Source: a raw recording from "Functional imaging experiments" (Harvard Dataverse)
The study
Two-photon imaging of one mushroom body output neuron type (MBON03, MBON04 or MBON22) in 27 tethered Drosophila. Each fly has five 5-min trials: alone, before, during, and 1 h and 2 h after a second fly enters the arena. The alone trial is the control.

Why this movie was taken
It is trial 5 of 5 for one adult female, head-fixed on an air-supported ball and inferred from the label "iso" to be single-housed; the second fly entered 2 h earlier and is still there. Three panels show one field with neurites of MBON03 (MBON-beta'2mp). Top, green: GCaMP6s, a calcium sensor. Middle: GCaMP6s dF/F, black (0 or less) through purple and orange to pale yellow (2 or more); F0 is each pixel's 20th percentile in this movie, with dim pixels damped. Bottom, magenta: tdTomato, a calcium-insensitive structural marker. Single plane, 0.311 µm/pixel, 300 frames 1.00 s apart (0 to 300.6 s), each the mean of 8 raw frames; rigidly aligned and smoothed. No timed stimulus; walking and encounters are not shown. Focal drift, deformation and bleaching are uncorrected, so changes shared with tdTomato may not be calcium. The authors excluded the first minute because of possible effects of laser-scanning onset.

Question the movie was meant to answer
Does the calcium signal in these neurites change over the trial, and if so, when and where?

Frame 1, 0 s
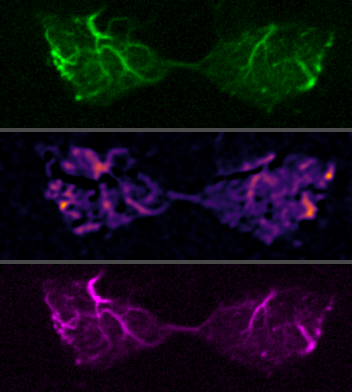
Two fan-shaped neurite fields of MBON03 flank the midline, joined by a thin bridge. Other work finds one MBON03 per hemisphere, glutamatergic, with its arbor in the opposite side's β'2mp compartment of the medial lobe [PMC4273437], so the fans probably belong to two sister cells and the bridge to their crossing neurites. There MBON03 pools Kenyon cell input whose strength local dopamine neurons can change; the glutamatergic group that includes it supports memory expression and, in sleep studies, wakefulness [PMC4416108, PMC4637407]. Spikes and synaptic input raise calcium, which brightens GCaMP6s within a fraction of a second and fades over about a second or more, so these averaged frames report slow or sustained activity rather than single spikes. The trial asks whether this output fluctuates or drifts in a fly that has had company for two hours.

At the start, calcium signal is modestly above each pixel's low baseline through much of both fans and in the bridge, with the highest dF/F in patches at their outer edges and at a branch point in one fan. This could be mild activity shared by both sides, perhaps evoked by laser onset. However, strips of zero dF/F run beside raised branches, as expected if the tissue later shifts or deforms. Since tdTomato marks the same branches, the local hotspots are not yet evidence of compartmental calcium; later frames must separate activity from movement and bleaching.

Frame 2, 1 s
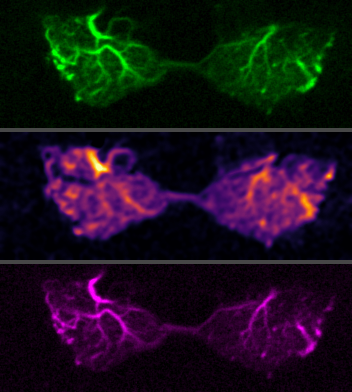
MBON03's calcium rises within about a second across both fans and the bridge. GCaMP6s in the fine neurites brightens by 34 to 39% while tdTomato brightens by only about 6%, so most of the rise is not movement. The two sides rising together suggests shared drive, such as common Kenyon cell or arousal-related input. A response to laser onset is at least as likely this early, because this fly's four other trials, including the one alone, also open with a smaller GCaMP6s step in the first second.

The tissue also moved. TdTomato now shows a side branch running toward the outer edge of one fan and a branch along the upper border of the other. These lie close to the zero-dF/F strips seen at 0 s, so the strips were probably branches out of the plane rather than silent dendrite, and their partial filling is mostly a focus change.

The thick process entering one fan now has dF/F near 2. Its tdTomato is little changed, which favours calcium, but a low F0 from later drift could exaggerate the value.

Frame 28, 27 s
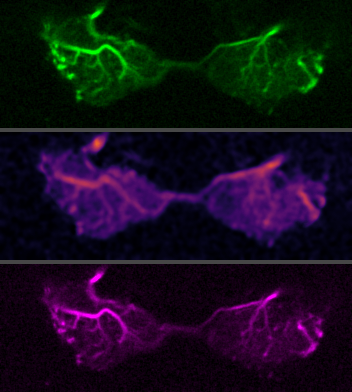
MBON03's calcium stays high to about 5 s, subsides in both fans by 17 s, then rises again on both sides to a second peak at 21 to 22 s. TdTomato at 18 s shows nearly the same branches as at 1 s, yet dF/F is lower through the fine neurites on both sides, so the first fall is probably real calcium rather than focus. TdTomato in the fine neurites is also steady from 17 to 22 s, so the second rise is calcium too, and it fades by 28 s. A shared drive that lapses and returns would fit; recovery from laser onset could explain the first fall but not easily the return.

Between 18 and 27 s the tissue moves through the imaging plane. The lower part of the thick process fades while a branch toward that fan's outer edge and the other fan's upper-border branch strengthen, in both GCaMP6s and tdTomato. These branch changes are mostly focus, whereas the diffuse signal through the fans at 23 to 25 s is probably the waning second rise.

The process's dF/F near 2 now looks largely like a focus effect: it stayed high while the fans dimmed, then fell as the process left the plane.

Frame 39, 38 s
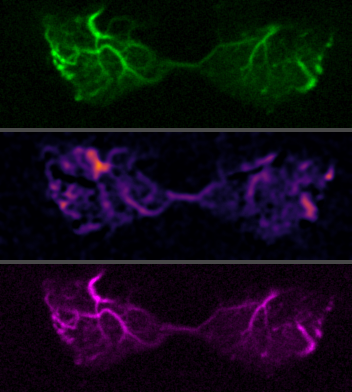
MBON03 produces another brief, bilateral calcium rise. From a lower level at 29 s, dF/F climbs through the fine neurites of both fans by 31 to 32 s, then subsides through 36 s. TdTomato shows much the same branches from 29 to 32 s, so calcium is the best explanation. Shared input to the two sides, perhaps Kenyon cell or state-related drive, would fit. Repeated rises half a minute in are harder to explain by laser onset alone, though this is still inside the excluded minute.

By 38 s the fans are dimmer and patchy, and part of this is movement: the outward branch in one fan and the other's upper-border branch weaken in tdTomato too, and zero-dF/F strips return where they lay at 0 s. This supports reading them as branches out of focus.

The thick process has returned to the plane. It peaks with the fans at 32 s, so the earlier focus explanation needs refining: calcium probably adds to its exaggerated dF/F.

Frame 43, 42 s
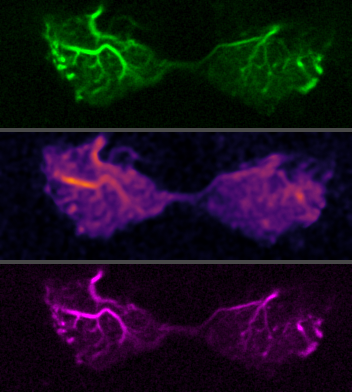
MBON03's calcium climbs on both sides again, starting before the dendrites shift through the imaging plane. Between 38 and 40 s the plane hardly changes and the fans keep their patchy pattern, yet GCaMP6s in the fine neurites brightens by about 12% with tdTomato up by 2% at most. It gains about as much again by 42 s. Shared Kenyon cell or state-related drive would fit.

The tissue moves on top of this rise. At 41 s the zero-dF/F strips fill, and by 42 s the branch toward one fan's outer edge and the other's upper-border branch stand out in both GCaMP6s and tdTomato, while the bridge and the lower thick process weaken in both. The outward branch, now the brightest part of the dF/F, is largely a focus effect: its tdTomato rises by about 80% in two seconds, as much as its GCaMP6s.

A bout of walking or struggling could both move the brain and excite this neuron. In other flies much of the brain becomes more active during walking [PMC10168698], but behaviour is not shown here.

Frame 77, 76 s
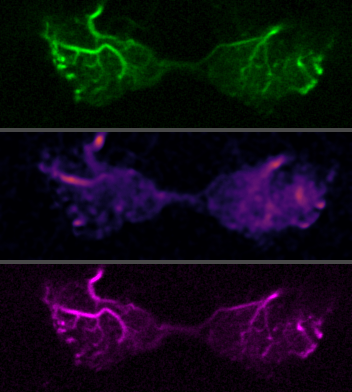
MBON03's calcium keeps rising and falling over seconds rather than settling. Between 42 and 48 s dF/F falls through the fine neurites of both fans while tdTomato shows nearly the same branches, so calcium probably dropped. It climbs unevenly to a bilateral peak at 68 to 69 s and is still up at 70 s, when the depth resembles that at 53 s and the fans were dimmer, which favours a real rise. This one comes after the excluded first minute, so laser onset is an unlikely cause; fluctuating Kenyon cell or state-related drive would fit.

By 76 s the signal has dropped again, too quickly for bleaching. One fan is low while the other keeps moderate dF/F, the reverse of 59 s. Activity may differ between the sides, but a slight tilt of the brain could do the same.

The outward branch stays raised at 76 s while its fan dims, supporting the focus explanation. At 53 and 70 s its dF/F falls and deeper-running branches take over, following the plane shift in tdTomato.

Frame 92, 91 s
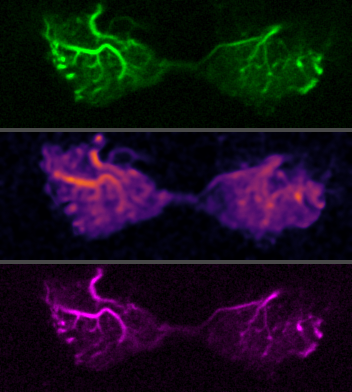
MBON03 produces a clear bilateral calcium rise by 91 s, after a smaller one. Both fans are low at 78 s, moderately raised at 81 to 84 s, low again by 86 to 88 s, then strongly raised three seconds later through both fine neurites and main branches. From 88 to 91 s GCaMP6s in the fine neurites brightens by about a third on both sides while tdTomato gains only 3 to 6%. Calcium is therefore the best explanation, and shared Kenyon cell or state-related drive would fit. The side difference at 76 s did not last, so it is weak evidence for independent activity.

At 86 s the tissue briefly shifts: zero-dF/F strips return and the outward branch reaches about 2 as its tdTomato strengthens, mostly a focus effect. Focus may still add to that branch at 91 s.

The bridge's dF/F hardly changes at 91 s, but its GCaMP6s brightens by 8% while its tdTomato weakens by nearly 20%. Relative to the structural marker its calcium therefore probably rises with the fans.

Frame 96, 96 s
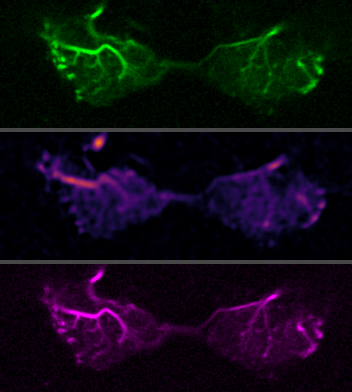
MBON03's calcium subsides on both sides after the 91 s peak. DF/F falls through the fine neurites of both fans by 93 s and is low by 96 s, whereas tdTomato in those neurites is much the same, so the drop is mainly calcium. A decline over about five seconds fits input that stops or wanes while the sensor decays. The parallel timing again suggests shared drive ending, although its source is not shown.

The tissue also shifts after 92 s. In tdTomato, the lower thick process weakens as its far end strengthens, so the near-zero strip beside the process and the end's dF/F of about 2 at 95 s are largely focus effects. The other fan's upper-border branch also strengthens in tdTomato, which explains its local hotspot. From 95 to 96 s, however, tdTomato barely changes while dF/F falls in the fans, the outward branch and the process's end together. Calcium therefore probably contributes to those hotspots as well, on top of focus.

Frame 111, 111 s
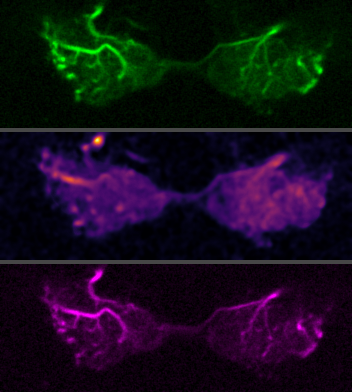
MBON03's calcium falls to a low, then rises on both sides and stays up longer than in the 91 s episode. Both fans are dim at 99 to 100 s, start up at 101 s, climb by 103 s, and remain raised, with some fluctuation, through 111 s. The plane shifts meanwhile, but tdTomato shows similar branches at 99 and 109 s, and similar fine neurites at 96 and 111 s, while dF/F is higher at the later time in each pair. Calcium is therefore the best explanation. Since GCaMP6s decays over about a second or more, eight seconds of elevation suggests continuing or repeated input, perhaps Kenyon cell or state-related drive.

The fan opposite the thick process is somewhat higher at 109 and 111 s. Its drive may be stronger, but tilt or a side difference in F0 could also cause this.

The hotspot moves along the thick process, from its lower part to its far end by 111 s, and the bridge dims at 103 to 106 s and then returns; both are probably largely focus effects.

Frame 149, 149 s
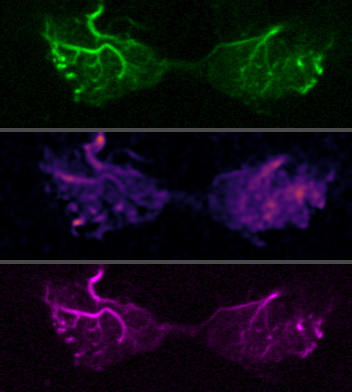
MBON03 stays active on both sides for most of this interval, extending the elevation that began near 103 s to roughly 45 s, the longest so far. Calcium never settles: it peaks in both fans at 118 to 120 s, again at 123 to 124 s and at 131 to 132 s, with partial dips between. At 124 s tdTomato shows much the same branches as at 117 s, yet GCaMP6s is 16% brighter in the fan with the thick process. A sensor that decays in about a second or more cannot hold this level after one burst, so input, perhaps Kenyon cell or state-related drive, must keep returning. The outward branch and the process's end reach about 2 at 124 s with little tdTomato gain, so calcium adds to their focus-exaggerated values.

The elevation then wanes unevenly. The fan opposite the thick process has one more peak at 147 s that the first fan barely shares, and by 149 s the first fan is low while the opposite fan stays moderately raised. Zero-dF/F gaps and a bright outward branch at 143 s show the plane shifting too, so tilt remains as plausible as independent drive. The bridge's dF/F also shrinks by 149 s, but its tdTomato falls by 15%, so much of that loss is focus.

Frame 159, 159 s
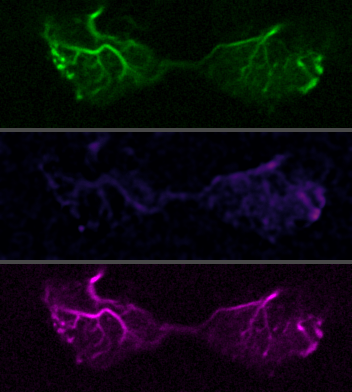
MBON03's calcium rises briefly on both sides, then falls to its lowest level so far. Both fans dim by 152 s, rise together at 154 s and decline through 159 s. TdTomato shows similar branches at 151 and 154 s, but dF/F is higher through the fine neurites at 154 s, which favours a real calcium rise. TdTomato also matches well between 152 and 159 s, yet dF/F is lower at 159 s, so shared excitatory drive has probably waned. With tdTomato preserved, a five-second fall is not bleaching.

Movement shapes the details. At 157 s the outward branch and the process's end stay hot while their fan empties, then both collapse by 159 s as the plane shifts. The bridge returns at 152 and 159 s when the fans are low, so its earlier loss was probably mostly focus. The opposite fan falls less completely, which tilt could explain.

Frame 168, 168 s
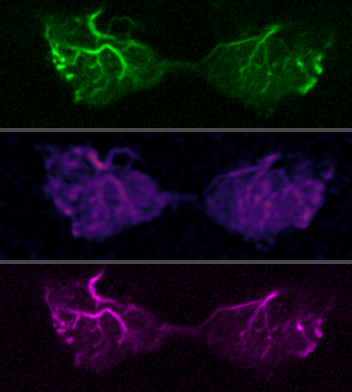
MBON03 falls to its lowest calcium level yet, then climbs steeply on both sides. By 163 s the fan with the thick process is almost entirely at baseline; the other fan empties more slowly. Because F0 is the 20th percentile, this marks a trough in activity rather than proven silence. Weak, patchy dF/F at 165 s becomes a diffuse bilateral rise at 167 s, with the sharpest increase in the next second.

From the trough to 168 s GCaMP6s in the fine neurites brightens by more than half on both sides, against about 8% for tdTomato, so calcium explains most of the rise. Near-simultaneous recruitment from a shared low favours common drive, perhaps Kenyon cell or state-related input, and recovery from the trough argues against bleaching as its cause.

The thick process's hotspot is partly focus: its lower part strengthens in tdTomato while its far end weakens. The bridge's dF/F rises only a little, but its GCaMP6s brightens by about a quarter with tdTomato unchanged. Its calcium therefore probably rises too, though by less than in the dendrites at this moment.

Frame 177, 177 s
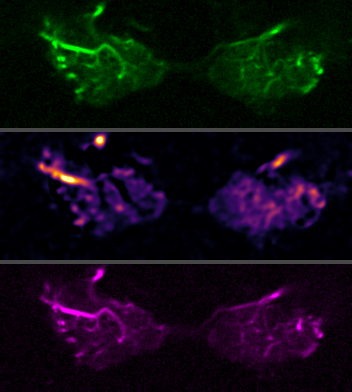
MBON03's calcium stays raised on both sides for about seven seconds after the 168 s climb, which suggests continuing or repeated input rather than a single brief burst. From 169 to 175 s, dF/F remains moderate through the fine neurites of both fans while tdTomato shows broadly the same branches. The fan with the thick process dips at 173 s and partly recovers a second later; the opposite fan stays higher, so its drive may be stronger, although tilt or F0 could bias the comparison.

By 177 s a sharp plane shift complicates the picture. The outward branch and the process's far end reach about 2 as the outward branch strengthens in tdTomato and the lower process fades, so these are largely focus effects. Their fan turns patchy, but its fine neurites lose little GCaMP6s relative to tdTomato, and the opposite fan's diffuse signal holds, so activity probably persists on both sides.

The bridge brightens at 173 s as the first fan dips, but its tdTomato brightens with it. Relative to that marker, bridge calcium follows the fans, so the opposing change is focus.

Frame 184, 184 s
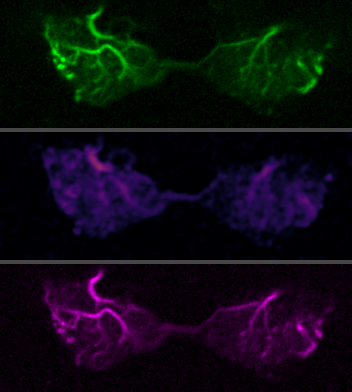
MBON03's calcium episode winds down on both sides, after a last brief rise in the fan opposite the thick process. That fan climbs at 178 to 179 s and falls by 183 s. TdTomato shows nearly the same branches at 178 and 183 s, yet dF/F is lower at 183 s, clearly in that fan and only slightly in the other, so calcium probably fell as shared Kenyon cell or state-related drive waned.

The outward branch and the process's end fall from near 2 between 177 and 182 s. Their tdTomato falls by 13 to 15% while the lower process and bridge strengthen, so much of this loss is focus, with waning calcium probably adding to it.

At 184 s the plane shifts abruptly: the lower thick process and bridge strengthen in tdTomato, and the outward hotspot disappears. The first fan brightens diffusely as the opposite fan dims, so the side difference seen since 177 s depends partly on depth and is weak evidence for stronger drive on one side. The smooth signal now in both fans is consistent with modest remaining activity.

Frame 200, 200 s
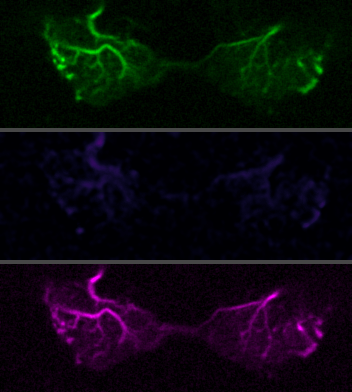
MBON03 has another brief calcium rise on both sides, then falls to a bilateral low about as deep as the 163 s trough. Modest dF/F persists through 189 s, jumps in both fans within one second at 190 s, and declines from 192 s through 197 s. At the jump GCaMP6s in the fine neurites brightens by 13 to 19% against 1 to 3% for tdTomato, and by 197 s it has lost about 30% against 4 to 8%. Calcium best explains both changes, as expected if shared Kenyon cell or state-related drive surges and wanes.

By 200 s both fans are near baseline, with only faint signal along the main branches. The outward branch loses its hotspot as the plane shifts again, but tdTomato now closely resembles that at 184 s, when both fans were clearly raised. This supports reading the smooth signal at 184 s as real activity, and a fall this quick with tdTomato preserved is not bleaching.

The bridge also drops to near zero while its tdTomato dims only slightly, so its calcium probably falls with the dendrites, although focus may contribute.

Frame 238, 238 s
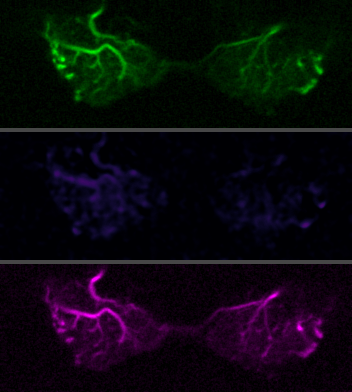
MBON03 stays in a low calcium state across these 38 seconds, broken by three small bilateral rises. Both fans empty further by 206 s, then regain faint signal at 212 to 214 s. A clearer rise peaks at 226 to 227 s, more visible in the fan opposite the thick process, and is gone by 230 s. From the next low, GCaMP6s in the fine neurites brightens by 26 to 28% between 235 and 238 s against 3 to 4% for tdTomato, so this third rise is also calcium. Reduced shared drive, perhaps from Kenyon cells or behavioural state, with weak returns, would fit; slow bleaching could deepen the low but not produce reversals.

Even the strongest of these rises is well below the earlier episodes, so the neuron has probably changed from frequent to sparse, weak activity. In dF/F the opposite fan is the higher one at 224 to 228 s and the fan with the thick process at 238 s. This alternation may reflect tilt rather than independent activity.

The outward branch and the process's end light up at 206 s while their fan is empty, probably mostly a focus effect.

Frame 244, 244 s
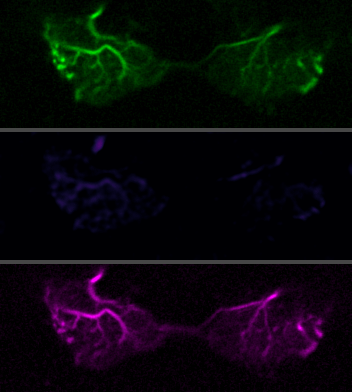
MBON03 stays in its low calcium state, with no sustained recovery. The weak rise at 238 s fades over the next few seconds, faster in the fan opposite the thick process, and by 242 to 243 s almost all fine neurites are at baseline. TdTomato still shows the branches in both fans, so the low is not explained by loss of the neurites from the plane; reduced shared drive, perhaps from Kenyon cells or behavioural state, still fits.

The outward branch flares at 240 s amid a patchy fan and is gone a second later, which points to brief movement more than local calcium. The hotspot's shifts between the thick process's far end and lower part fit the same cause.

By 244 s faint dF/F returns, mainly in the fan with the thick process. GCaMP6s in the fine neurites of both fans is 8 to 10% brighter than a second before while tdTomato is no brighter, so this may be a weak calcium rise. The bridge stays near zero although tdTomato shows it well, consistent with low calcium there.

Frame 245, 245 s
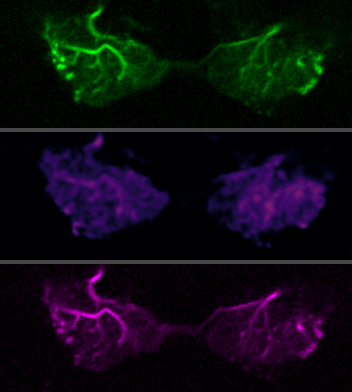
MBON03 breaks out of its low state with an abrupt calcium rise on both sides. Within one second dF/F goes from near baseline to moderately raised throughout both fans, in fine neurites as well as main branches. GCaMP6s in the fine neurites brightens by 34% in one fan and 63% in the other, against 5 and 11% for tdTomato, so calcium explains most of the rise. This is one of the cleanest onsets so far. The sensor evidently still responds, so bleaching is unlikely to account for the preceding low; shared drive, perhaps from Kenyon cells or behavioural state, probably fell away and then returned.

The fan opposite the thick process rises more, especially in its middle and outer parts. Its input may be stronger, though local F0 or slight movement could exaggerate the difference.

The bridge's dF/F stays near zero, which hides a real change: its GCaMP6s brightens by about 40% while its tdTomato weakens by 8%. Calcium therefore probably rises in the bridge too, from a level too low relative to F0 for dF/F to show it.

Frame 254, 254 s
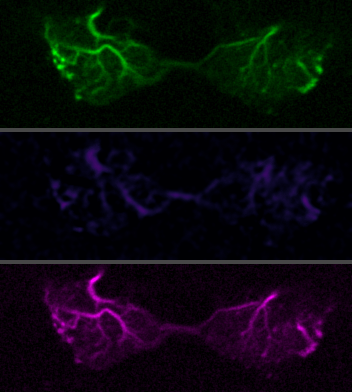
MBON03's calcium declines on both sides after the 245 s onset, with most of the episode gone in about nine seconds. Both fans stay moderately raised at 247 s, weaken by 249 s, hold briefly at 250 s and are faint by 253 s. TdTomato shows much the same branches at 245 and 253 s, and weakens by only 2 to 3% in the fine neurites as GCaMP6s loses about a quarter, so falling calcium best explains the loss. The decline lasts longer than one brief burst would be expected to leave in GCaMP6s, so shared drive, perhaps from Kenyon cells or behavioural state, probably tapered off. At 254 s a small part of the rise still remains.

The outward branch and the process's far end flare at 248 and 251 s while their fan thins, mostly a focus effect. By 254 s the plane has shifted: tdTomato shows the outward branch weaker and a branch toward the midline stronger, matching where faint dF/F remains.

The bridge is weakly raised at 247 s, and again at 254 s when the dendrites are low. Its tdTomato is nearly half again as strong at 254 s as at 245 s, so the late signal is focus; relative to tdTomato, bridge calcium falls with the fans.

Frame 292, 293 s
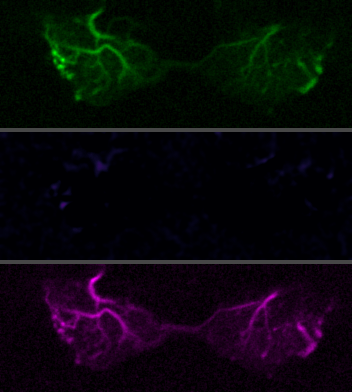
MBON03 settles into its deepest and longest low, with calcium falling on both sides and in the bridge. The remaining dF/F fades by about 260 s and is almost absent to 287 s, while tdTomato still shows the same branches, so the neurites have not left the plane. Beneath zero dF/F the signal keeps sinking: from 254 to 287 s GCaMP6s in the fine neurites loses 30 to 41% against 6 to 8% for tdTomato, and the bridge loses 45% against 17%. Weak shared drive, perhaps from Kenyon cells or behavioural state, would fit. GCaMP6s bleaching may deepen the low, but the tdTomato-corrected floor does not sink steadily like this in three of this fly's other trials. Such late frames set F0 in the fans, so baseline here need not mean silence.

Branches keep moving in and out of focus as much as before, so the low does not come with a quieter brain.

The faint dF/F patches at 293 s, on the thick process and outer edges, are probably mostly focus. The fine neurites look empty, yet their GCaMP6s brightens by about 20% on both sides within a second with tdTomato unchanged: a small calcium rise that stays below F0.

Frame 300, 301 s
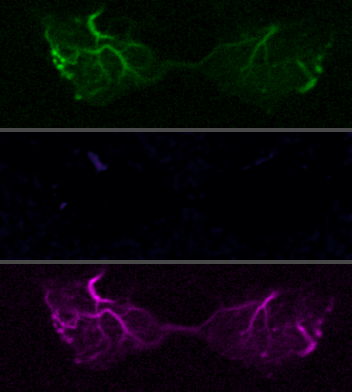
MBON03 ends the trial still in its low calcium state, with no large episode in these last eight seconds. The small rise at 293 s fades by 295 s and another follows at 298 to 299 s, when GCaMP6s in the fine neurites of both fans brightens by about 13% against 2 to 3% for tdTomato. Both stay below F0, so dF/F shows almost nothing in the fans or bridge, and the faint flicker on the thick process and outer edge is probably slight movement. TdTomato still shows all of these branches, so the low is not loss of the neurites from the plane.

Over the whole trial, MBON03's calcium rose and fell in both fans over seconds until about 200 s, then stayed mostly low apart from the 245 s episode and weaker rises. That bilateral timing favours shared drive, perhaps from Kenyon cells or behavioural state. Independent activity on the two sides, or in single branches, was not established. TdTomato lost about 30% over the trial, so dF/F alone overstates the decline, but GCaMP6s fell further than the marker. This fly's alone trial shows similar bilateral episodes and a long low, so neither requires company; whether company shaped their timing cannot be judged without behaviour and more flies.

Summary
MBON03 pools Kenyon cell input in the β'2 compartment, where local dopamine neurons can change input strength; the glutamatergic group that includes it supports memory expression and, in sleep studies, wakefulness [PMC4416108, PMC4637407]. In this movie, calcium in both dendritic fans, probably two sister cells, rose and fell together over seconds. After rises near 1 to 5, 21, 31 and 42 s, within the excluded minute, clear bilateral episodes came at 68, 91, 103 to about 148 (with repeated peaks), 154, 168 to 180 and 190 s. The long ones outlast what one brief burst leaves in GCaMP6s, suggesting sustained or repeated input. Troughs came between them, deep at 163 s. From about 200 s, MBON03 stayed mostly low, apart from small rises, such as those at 226 and 238 s, and an abrupt episode at 245 s that had largely faded by 254 s. Shared timing favours common drive, perhaps from Kenyon cells or behavioural state. TdTomato showed repeated plane shifts, which explain most of the hotspot signal on thick branches.

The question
Yes for whether and when; only partly for where. At 88 to 91, 163 to 168 and 244 to 245 s, GCaMP6s in the fine neurites of both fans brightens by 33 to 63% while tdTomato gains 3 to 11%, and at 190 to 197 s it loses about 30% against 4 to 8%. Activity is also lower late in the trial. TdTomato itself fades by about 30%, which inflates the early dF/F, but GCaMP6s relative to tdTomato is still about 30 to 40% lower after 254 s than at 60 to 200 s. Faster GCaMP6s bleaching is not a likely full explanation, because the tdTomato-corrected floor stays roughly level in three of this fly's other trials. Both fans and probably the bridge take part; differences between sides or single branches are not separable from focus. The first-second rise is doubtful, since all five trials open with one. Any effect of company cannot be judged here: the alone trial shows similar episodes.

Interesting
1. The two fans rise and fall nearly together: after slow trends are removed, their tdTomato-corrected signals correlate at about 0.85, strongest with no lag. This could mean shared input or coupling across the midline; the bridge probably carries neurites that cross it, but its function is not shown. I am confident of the synchrony, unsure of its cause. Faster volumetric imaging of both sides while silencing one side's input would test it.

2. The late low does not come with a quieter brain: branches shift in and out of focus as much after 254 s as before, and movement between frames has little relation to calcium. Brain movement is therefore a poor stand-in for behaviour here, and MBON03 may follow walking or arousal that this trial does not show. Confidence is moderate for the movement, low for the behaviour. Ball tracking and a calcium-insensitive GFP control, with depth correction, would test this.

3. The bridge looked silent in dF/F at the 245 s onset, yet its GCaMP6s brightened by about 40% as its tdTomato weakened. Corrected by tdTomato, it follows the fans through the trial, so calcium probably spreads into, or rises in, the crossing neurites too. Confidence is moderate, because the bridge is thin and focus-sensitive. Fast volumetric ratio imaging, with single-cell labelling to identify its neurites, could show whether it lags the dendrites.

